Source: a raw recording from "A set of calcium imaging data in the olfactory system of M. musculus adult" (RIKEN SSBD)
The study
In vivo two-photon GCaMP imaging of the living adult mouse olfactory system: sensory neuron cell bodies, their axon terminals in glomeruli, and mitral/tufted cells. The collection compares activity during nasal airflow (natural breathing, artificial sniffing or continuous flow) and during odors at several dilutions.

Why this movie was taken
It is one trial of a series with octylamine 1:100 under continuous or periodic airflow. This one is labelled continuous airflow, in place of sniff pulses; the odor itself may be pulsed. Odor, dilution, airflow and target (mitral/tufted cell dendrites in glomeruli of the olfactory bulb) are inferred from labels or context; the GCaMP variant is not recorded. Both panels show the same 509 x 24 µm strip, 0.66 µm per pixel. Top: fluorescence (gray, gamma 0.8, lightly smoothed). Bottom: dF/F against the mean of 47-52 s, 4 µm blur: black no change, red +30%, yellow +80%, white +150% or more, blue -25%, cyan -50%. There are 207 frames, 0.106 s apart, each the mean of 3 scans, from 47.0 to 68.8 s of a 76 s recording. Stimulus times are not recorded; odor onset near 54 s is only inferred from other trials sampled in this series. Motion, bleaching and detector offset are not corrected. No breathing trace.

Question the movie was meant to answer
Does mitral/tufted cell fluorescence change around the presumed odor period under continuous airflow, and if so where, when and in which direction?

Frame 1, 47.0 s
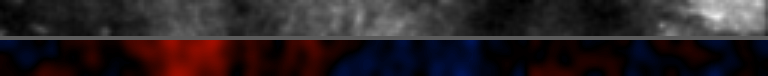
Mitral and tufted cells, the output neurons of the olfactory bulb, probably supply the GCaMP signal here, through the dendritic tufts they send into glomeruli. Each glomerulus collects axons from sensory neurons expressing the same odorant receptor. These axons release glutamate onto the tufts, while periglomerular and short-axon cells feed back inhibition, so calcium in a tuft can rise or fall with an odor. Sensory neurons can also respond to airflow itself, and sniffing normally packages their input into bursts. Steady airflow should remove that artificial rhythm, so the trial asks whether octylamine still drives or suppresses these cells, and in which glomeruli.

No odor is presumed to be present yet, but the network does not look silent. One dimly fluorescent domain, about 50-60 µm wide and so plausibly one glomerulus, sits about 15% above its own 47-52 s mean. The brighter neuropil in the middle of the strip and the brightest tuft region, at the far end, are within a few percent of their means. That brightness may reflect more GCaMP or better focus as much as more calcium. The uneven pattern suggests spontaneous or airflow-driven activity that differs between glomeruli, although one frame cannot exclude tissue motion or noise.

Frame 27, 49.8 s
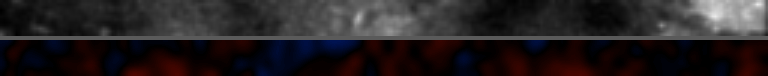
The tufts settle into no new state before the presumed odor. Their calcium signal instead fluctuates around baseline, glomerulus by glomerulus. The dim domain that began about 15% high is near its mean by 47.4 s, sinks to about 12% below it at 48.4 s and touches baseline at 48.8 s. After another shallow dip it fires a fresh bout, about 15% high at 49.4 s, and is back at baseline by 49.8 s. Its high and low phases fill nearly the same 50-60 µm territory, which strengthens the reading of one glomerulus whose tufts share input. The middle neuropil rises about 12% at 47.8-48.0 s, and the bright far tuft about as much at 48.4 s, just as the dim one dips.

These staggered, opposite changes, with tissue that shifts by less than 1 µm, argue against a single focus or position change. Probably, spontaneous bursts, or uneven drive from the steady flow, reach each glomerulus separately. Because the mean includes those bursts, a dip may be a pause between them and not active inhibition. By 49.8 s only weak, patchy deviations remain, so an odor response must outlast or exceed these sub-second swings.

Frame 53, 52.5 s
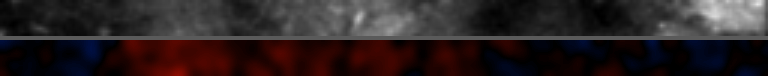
The dim glomerulus keeps flickering before the presumed odor, in quick, irregular swings of a few hundred milliseconds. Its tufts dip about 8% at 50.1-50.2 s, rise about 7% by 50.9 s, dip again at 51.2 s, then peak at about 13% near 51.5 s and 11% near 52.0 s, and are about 9% up at 52.5 s. The high phases again fill one territory with a fairly sharp edge, as expected if tufts sharing one glomerulus are excited together. Brief bursts of glutamate input or local dendritic excitation would fit, although the cause is not visible.

The other glomeruli are quieter. The middle neuropil dips about 6% at 50.2 s and otherwise stays within about 5% of its mean; the far tuft dips about 10% near 50.8-50.9 s. Neither beats at the 0.6 s interval of artificial sniffs, whereas under periodic airflow the same two territories oscillate by 11-18% before the odor. Steady flow has therefore removed the sniff-locked drive from them, and what remains in the dim glomerulus is its own ongoing activity, not octylamine.

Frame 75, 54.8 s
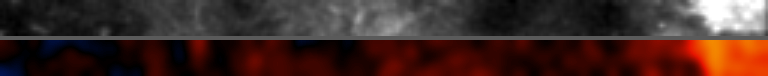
Mitral and tufted cells of the brightest glomerulus are now strongly excited, the first change that clearly exceeds the ongoing swings. Their tufts stay within about 10% of their mean until 54.5 s, edge up to 10-16% at 54.6-54.7 s, then reach about 45% by 54.8 s, across the whole visible tuft with a sharp border. Such a rise, most of it within 0.2 s, fits synchronous glutamate release from sensory axons sharing one receptor, probably amplified by dendritic spiking and coupling among the tufts. Its timing suits octylamine arriving near 54 s and crossing the nose, and in a second continuous-airflow trial the same tuft fires within 0.1 s of the same moment, so a spontaneous burst is unlikely. The 8-10% dip at 54.1-54.4 s is too small to call inhibition.

The dim glomerulus keeps its own rhythm, about 7% low at 53.2 s, 18% high at 53.7 s and 13% high at 54.4 s, then near baseline as the bright one fires. The bright glomerulus therefore leads. Its flank is already up about 13%, and other territories by 5-8%, which could be early recruitment or scattered light.

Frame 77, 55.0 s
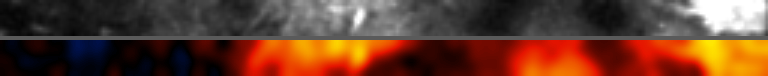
Excitation now spreads from one glomerulus to several, in an orderly volley of sensory input. The brightest tuft peaks at about 70% above its mean by 54.9 s and has just passed that peak. The middle neuropil starts rising at 54.9 s and averages about 45% by 55.0 s, 65% at its core, across some 80 µm, including a thin bright process, probably a dendrite. A dim territory about 50 µm wide, between the middle and bright regions, follows by 55.0 s at roughly 37%.

The three reach half of their rise at about 54.78, 54.95 and 54.99 s, and a second continuous-airflow trial recruits them in the same order within 0.1 s. A reproducible sequence fits an odor-driven volley better than a chance coincidence of spontaneous bursts. Receptors less sensitive to octylamine would probably drive their glomeruli later, although local inhibition could also delay them.

Part of the middle neuropil stays near baseline beside the active zone, and the 60 µm domain and the opposite end are essentially flat. Those sharp limits argue against a general focus shift and suggest glomerular boundaries.

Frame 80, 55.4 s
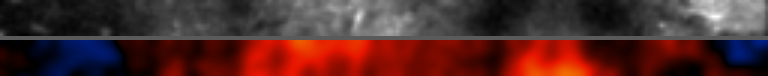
The glomeruli now part ways: the brightest glomerulus, first to fire, falls silent while its neighbours stay excited. Its tufts drop from about 63% above their mean at 55.0 s to 33% at 55.1 s, 6% at 55.3 s and their baseline at 55.4 s, with part of the core 10% below. A fall this fast needs glutamate drive to stop and calcium to clear quickly. Feedback inhibition from periglomerular cells probably helps end the burst.

The dim territory between middle and bright regions peaks later, averaging about 50% and reaching 70% at its core near 55.1 s, and still holds about 30% at 55.4 s. The middle neuropil declines from 47% to about 28%, so its input probably lasts longer, and the tufts bordering it join at about 16%.

Tufts near the opposite end sink to about 6% below their mean across some 50 µm, up to 10% at the core. The drop is small, and detector offset shrinks it in this dim tissue, but it exceeds their earlier scatter of about 2% and appears at the same moment in the repeat trial and under periodic airflow. It therefore looks like real suppression following the volley. Lateral inhibition could cause it, but in another study falls in mitral/tufted calcium almost always came with a fall in glutamate input (PMC8059884).

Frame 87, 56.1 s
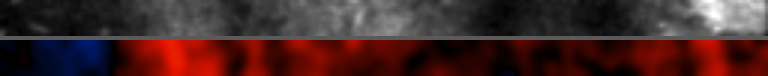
The mitral and tufted cells of the brightest glomerulus turn out to be pulsing, not simply switching off. Their tufts rebound to about 32% above their mean at 55.6 s, fall to about 11% below by 55.9 s and rise again to 14% by 56.1 s, after the first peak at 54.9 s. That interval of about 0.6 s equals one artificial sniff, and in a second continuous-airflow trial the peaks fall within 0.1 s of these. Free breathing would hardly align across trials, so octylamine probably still reaches the nose in pulses, or its onset sets a network rhythm. Each fall takes about 0.3 s, compatible with calcium clearance, and the tissue shifts by less than 1 µm.

The dim territory beside it decays from about 30% to 6% by 55.7 s and does not refire, as strong adaptation or inhibition after the first pulse would produce. The middle neuropil makes a smaller second peak, about 28% at 55.7 s, just after the bright tuft, then subsides to 13%.

The 60 µm domain next to the low end rises to about 23% by 56.1 s, a swing of its earlier kind. The low-end tufts hold 5-7% low throughout, so their suppression is sustained.

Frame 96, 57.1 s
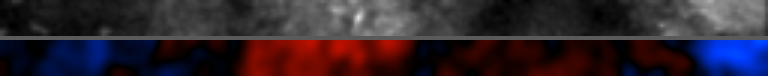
The brightest glomerulus keeps its 0.6 s beat, now around a lower level. Its tufts peak at 14% above their mean at 56.1 s and 8% at 56.7 s, with troughs about 19% below at 56.5 s and 57.1 s. The peaks shrink from cycle to cycle while the troughs deepen, as expected if each pulse of glutamate meets more adapted sensory axons or stronger feedback inhibition. This rhythm was absent before the presumed odor, and a repeat trial keeps nearly the same phase, which points to pulsed odor input and against breathing movement.

The middle neuropil peaks near 19% at 56.9-57.0 s, when the bright tuft is falling, so its tufts follow the bright glomerulus with a delay, much as they did at onset. The tufts bordering the middle dip about 6% meanwhile, before returning to their mean.

The 60 µm domain near the low end fires another bout of about 22% at 56.6 s and is at baseline by 57.1 s. It shows no fixed relation to the beat and bursts at other times in the repeat trial, so its activity is probably spontaneous. Low-end tufts stay 5-7% low, unaffected by these swings.

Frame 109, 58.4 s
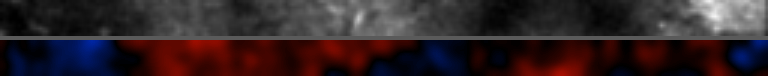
The middle mitral/tufted dendrites hold a moderate elevation while the brightest glomerulus goes on cycling. The middle neuropil stays about 8-16% above its mean with a peak of 24% at 57.6 s, probably because glutamate input outlasts each pulse or the coupled tufts stay depolarized.

The brightest tuft reaches troughs of about 20% below its mean near 57.1, 57.7 and 58.3 s, and peaks of only 3-6% above between them. Odor pulses apparently still arrive, but adaptation or feedback inhibition now lets each one do little more than lift the tufts back to baseline. The flanking dendrites beside it brighten almost in step yet stay positive, and small fixed structures elsewhere keep their sharpness, so the dips are more likely calcium than a focus shift.

The 60 µm domain climbs from just below baseline to about 15% by 57.6-57.8 s, collapses at 58.2 s, then returns to 11% by 58.4 s, independent of that beat. Low-end tufts remain 5-8% low through these cycles. The same abrupt onset and steady level occur in repeat trials, so lasting suppression fits better than drift or bleaching.

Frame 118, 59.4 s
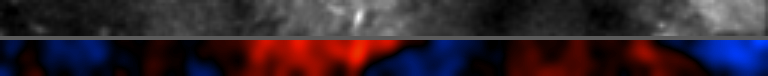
The middle mitral/tufted dendrites strengthen their activation while the 60 µm domain beside them drops out. The middle neuropil climbs gradually from about 12% above its mean to 21% by 59.3 s across roughly 80 µm, 33% at its core, its bright process included. The neighbouring domain falls from about 18% at 58.5 s to baseline by 59.4 s, so their shared elevation at 58.4 s did not mean a lasting common drive. Prolonged glutamate input to the middle glomerulus probably builds its calcium, perhaps with slow depolarization of coupled tufts.

The brightest tuft continues its 0.6 s cycle, with peaks of 9% at 58.5 s and 5% at 59.2 s and a trough of 18% below at 58.9 s, and is falling into the next by 59.4 s. Its drive is therefore maintained, though much weaker than the first pulse.

Tufts bordering the middle's active zone dip by about 7-8% at 58.6 and 59.3 s, one cycle apart, in a beat the repeat trial shares. Tissue displacement at this rhythm is far below 1 µm, so inhibition or a pause in input timed by the odor pulses explains these dips better than a sideways shift. The low-end tufts stay 6-7% low without interruption.

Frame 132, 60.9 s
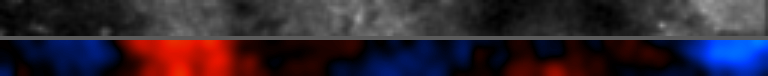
The 60 µm glomerular domain next to the low end fires another bout as the middle mitral/tufted dendrites fade. Its tufts rise from baseline to about 12-16% above their mean by 60.0-60.3 s, slip just below it at 60.6 s, then reach about 26% by 60.9 s across their whole territory. That fits tufts sharing renewed local input, as in their earlier bouts, and doesn't require a new odor event.

The middle neuropil falls to about 6% at 59.6 s, recovers to 16-18%, then drops to 2% by 60.9 s. Its bright process fades with it. Because that process belongs to the responding tufts, its fading more likely reports less calcium than poorer focus.

The brightest tuft completes further cycles, peaking at 8% near 59.7 s and 16% near 60.3 s with troughs of about 20% below between. It then sinks to 24% below at 60.75 s, the deepest trough so far, and has not rebounded by 60.9 s. A repeat trial reaches the same depth at the same time, so the pulsed drive may be ending there. Low-end tufts remain 4-9% low, which fits suppression lasting through the whole response.

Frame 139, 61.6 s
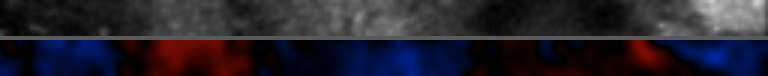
The brightest glomerulus loses its beat, which is the clearest sign that octylamine input has stopped. A peak was due near 61.0 s, but the tufts stay about 20% below their mean until 61.2 s and then climb smoothly to about 7% below by 61.6 s. The repeat trial and the periodic-airflow trials also lose their large odor response at this point, so the odor probably lasted about 6 s. A smooth undershoot fits lingering feedback inhibition, adapted sensory axons, or a slow potassium-driven hyperpolarization of the tufts.

The middle mitral/tufted dendrites lose what remained of their activation: the neuropil is about 11% above its mean at 61.0 s and 3% below by 61.4 s. The tufts bordering it are 6-9% low by 61.4-61.6 s. Loss of sensory drive now explains this best.

The 60 µm domain ends its bout separately, halving by 61.0 s and reaching baseline by 61.3 s, then rising to about 9% by 61.6 s. Low-end tufts are 6-10% low, slightly deeper than before, so their suppression outlasts the loss of the rhythm and probably depends on a slower process than pulse-by-pulse inhibition.

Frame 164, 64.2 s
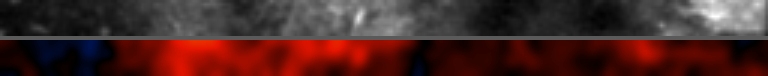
The middle mitral/tufted dendrites become active again after the response has ended. Their neuropil stays within 3% of its mean until 62.4 s, reaches about 11% by 62.9 s and 19% by 64.2 s. A repeat continuous-airflow trial and both periodic trials show a similar slow climb, so this is probably a post-odor rebound or after-discharge, perhaps through release from inhibition or odor lingering in the mucus. It lacks the abrupt volley of 54.8-55.0 s and carries no 0.6 s beat, so a new odor pulse is unlikely.

The brightest tuft also recovers, from about 7% below its mean at 61.6 s to baseline by 62.8 s and about 6% above by 64.2 s. The 60 µm domain follows its own course: about 12% low at 62.5 s, 10% high by 62.9-63.1 s, near baseline at 63.4-63.6 s, then 22% high at 64.2 s.

Low-end tufts stay about 8% low until 62.9 s, then recover steadily to about 2% low. Bleaching would not reverse like this. Fading suppression fits, because the fall and the return also occur at similar times in the repeat trial.

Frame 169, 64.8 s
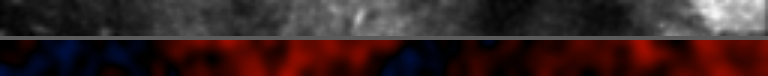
The middle mitral/tufted dendrites fire a brief, local burst that the other glomeruli do not share. Their neuropil climbs from about 19% above its mean to 38% by 64.5 s, about 60% at its core, concentrated in the part that includes the bright process, then falls to about 15% by 64.7 s. Synchronous glutamate input or dendritic spiking in a subset of tufts could drive this. The process brightens with the neuropil around it, as expected of a dendrite taking part.

The 60 µm domain declines meanwhile from about 22% to 4%, and the brightest tuft stays within 12% of its mean, which argues against a repeat of the widespread volley near 55 s. A repeat trial shows the middle raised at this time but no such sharp peak. The background elevation is therefore probably a reproducible after-effect of the odor, and the burst on top of it probably spontaneous.

Low-end tufts are only 2-4% low, so they keep most of their recovery from suppression.

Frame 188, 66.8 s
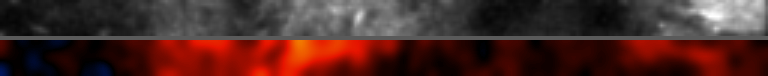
The middle mitral/tufted dendrites remain raised, with small bursts riding on the elevation. Their neuropil climbs from about 11% above its mean at 65.0 s to 24% at 65.4 s, falls to 13% within 0.2 s, then holds near 20% for most of a second and reaches 28% by 66.8 s, 40% at its core. Slow, continuing glutamate input or depolarization would hold the plateau, while brief local bursts add to it. A repeat trial shows a similar plateau with peaks at other times, so the elevation is reproducible and the individual bursts are not. The bright process is fainter at 66.8 s than at 66.1 s although the neuropil signal is higher, so better focus is unlikely to explain this peak.

The 60 µm domain peaks at about 15% near 65.0 s and 18% near 66.1 s, sits at baseline at 65.8 s, then joins the middle at 18%, probably by coincidence given its independent timing so far. The brightest tuft drifts up to about 11-16%, smoothly and without its earlier beat.

Low-end tufts return to their mean from about 65.5 s, so the suppression that began with the odor response has ended.

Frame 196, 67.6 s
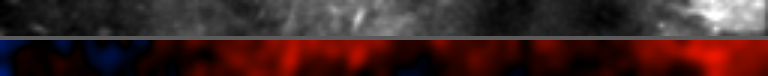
The 60 µm domain and the middle mitral/tufted dendrites separate again, so their joint rise at 66.8 s was only a brief overlap. The domain's tufts peak at about 33% above their mean at 67.0 s, 40% at the core, across the whole territory, then fall to about 7% by 67.2 s and baseline by 67.3 s. The middle neuropil runs out of step: it drops to about 17% at 66.9 s, then builds to 33% by 67.3 s, 44% at its core. Separate glutamate input to each glomerulus, ended by local feedback inhibition, probably explains this better than shared drive.

The middle then falls to about 14% by 67.6 s. Its bright process is still crisp at 67.5 s, which favours a real calcium decline over defocus.

The brightest tuft climbs slowly from about 11% to 20%, far below its 55 s volley. A repeat trial shows a similar late rise, so this too may be part of the slow after-effect of the odor. Low-end tufts stay within 4% of their mean.

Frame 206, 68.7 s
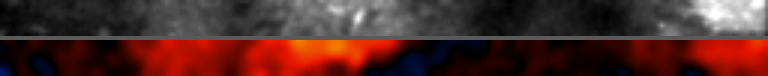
Three glomerular territories become active together, after taking different paths. The 60 µm domain's tufts stay near their mean until 68.2 s, dip about 5% at 68.3-68.4 s, then reach 21% above it by 68.7 s. The middle neuropil eases to about 11-13% at 68.2-68.3 s, recovers to roughly 20%, and averages 30% by 68.7 s, 46% at its core. The brightest tuft loses almost all of its earlier rise, touching 1% at 68.3 s, then returns to about 24%.

Shared centrifugal or residual sensory drive could lift all three within half a second, or independent bouts could coincide. The bright process is already crisp at 68.4 s, when the domain is low, which argues against focus alone. The low-end tufts, suppressed during the odor response, are now slightly above their mean, so nothing here repeats the earlier pattern of excitation with suppression.

In a repeat trial the brightest tuft is raised at this time but the 60 µm domain is not, which favours a chance overlap on a slow after-effect over a second odor response.

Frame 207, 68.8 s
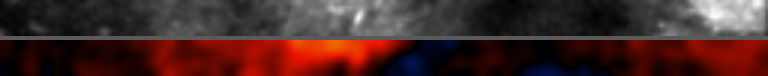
The three-way co-activation is already uneven: the middle mitral/tufted dendrites stay active while the 60 µm domain and the brightest tuft weaken. The domain's tufts drop from about 21% above their mean to 13% in 0.1 s, and the brightest tuft from 24% to 16%. The middle neuropil keeps about 26%, 40% at its core, with its bright process equally crisp. One frame is too short to separate calcium decay from noise.

The trial ends with three glomeruli above baseline and the low end back at it. The best answer to its question is a response from about 54.7 to 60.5 s: a near-synchronous volley in the brightest tuft, the middle neuropil and the dim territory between them, then a 0.6 s beat in the brightest tuft, a lower plateau in the middle and sustained suppression at the low end. All of these recur at almost the same times in a second continuous-airflow trial, so octylamine probably drives them, although no recorded stimulus time confirms it. The bouts of the 60 µm domain and the sharp late bursts of the middle do not keep their timing between trials and are probably spontaneous.

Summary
Mitral and tufted cells send dendritic tufts into glomeruli, where sensory axons excite them and local interneurons inhibit them, so their GCaMP signal reports the net result. From 47 to 54.5 s most territories stayed within about 10% of their mean, while one dim domain about 60 µm wide swung between roughly 12% below and 18% above. From 54.7 s the brightest tuft rose to about 70% by 54.9 s, followed by the middle neuropil (47%) and the dim territory between them (51%, 70% at its core) near 55.1 s. Probably, odor-driven glutamate release recruited all three. The dim territory fired once. The brightest tuft then beat every 0.6 s, through ten peaks up to 60.3 s, with later peaks of 3-16% above and troughs about 20% below its mean. The middle stayed mostly 6-24% above, and the low-end tufts sank 5-8%. After the last peak the brightest tuft fell to 24% below its mean and recovered smoothly by 62.8 s. From 62.5 s the middle climbed again to about 20%, with short bursts up to 38%, and the low end returned to baseline by about 65.5-66 s.

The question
Yes, with the odor times inferred. Excitation comes first, at 54.8-55.1 s, in the brightest tuft, the middle neuropil and the territory between them. Suppression starts in the low-end tufts by about 55.3 s and outlasts the excitation by several seconds. The brightest tuft combines both: pulses of excitation with dips and an undershoot below baseline. A second continuous-airflow trial repeats the onset within about 0.1 s, the beat, the suppression and the end near 60.5 s, and the tissue moves by less than 1 µm, so movement, drift or chance are poor explanations. Before the odor, the brightest and middle tufts lack the 0.6 s rhythm (about 1% or less) that reaches 11-18% under periodic airflow, and their odor responses are smaller (peaks of about 50-70% against about 110%). Steady flow therefore removes the airflow rhythm but not the odor response. The movie cannot confirm octylamine as the cause without stimulus times and an odor-free trial.

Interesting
1. The brightest tuft beats at exactly the artificial sniff interval although airflow is labelled continuous, and the beat exists only between 54.9 and 60.5 s. I am confident that it is tied to the response, because a second trial keeps nearly the same phase. Pulsed odor delivery is the likeliest cause; a network rhythm reset by odor onset is not excluded. A recording of odor concentration at the nose, and an odor given without pulses, would decide.

2. Low-end tufts are suppressed for about 9-10 s in a territory about 50 µm wide. I am fairly sure of the suppression, which appears in all four octylamine trials of this series examined, but not of its cause. Lateral inhibition is one option; in other work, falls in mitral/tufted calcium nearly always came with reduced glutamate input (PMC8059884). Imaging glutamate and calcium together, with and without GABA receptor blockers, would separate these.

3. The 60 µm domain ignores the odor and bursts at different times in each trial, so its activity is probably spontaneous or centrally driven. Confidence is moderate to high that it is not locked to octylamine. Stopping airflow, blocking the nostril and testing other odors would show what drives it.

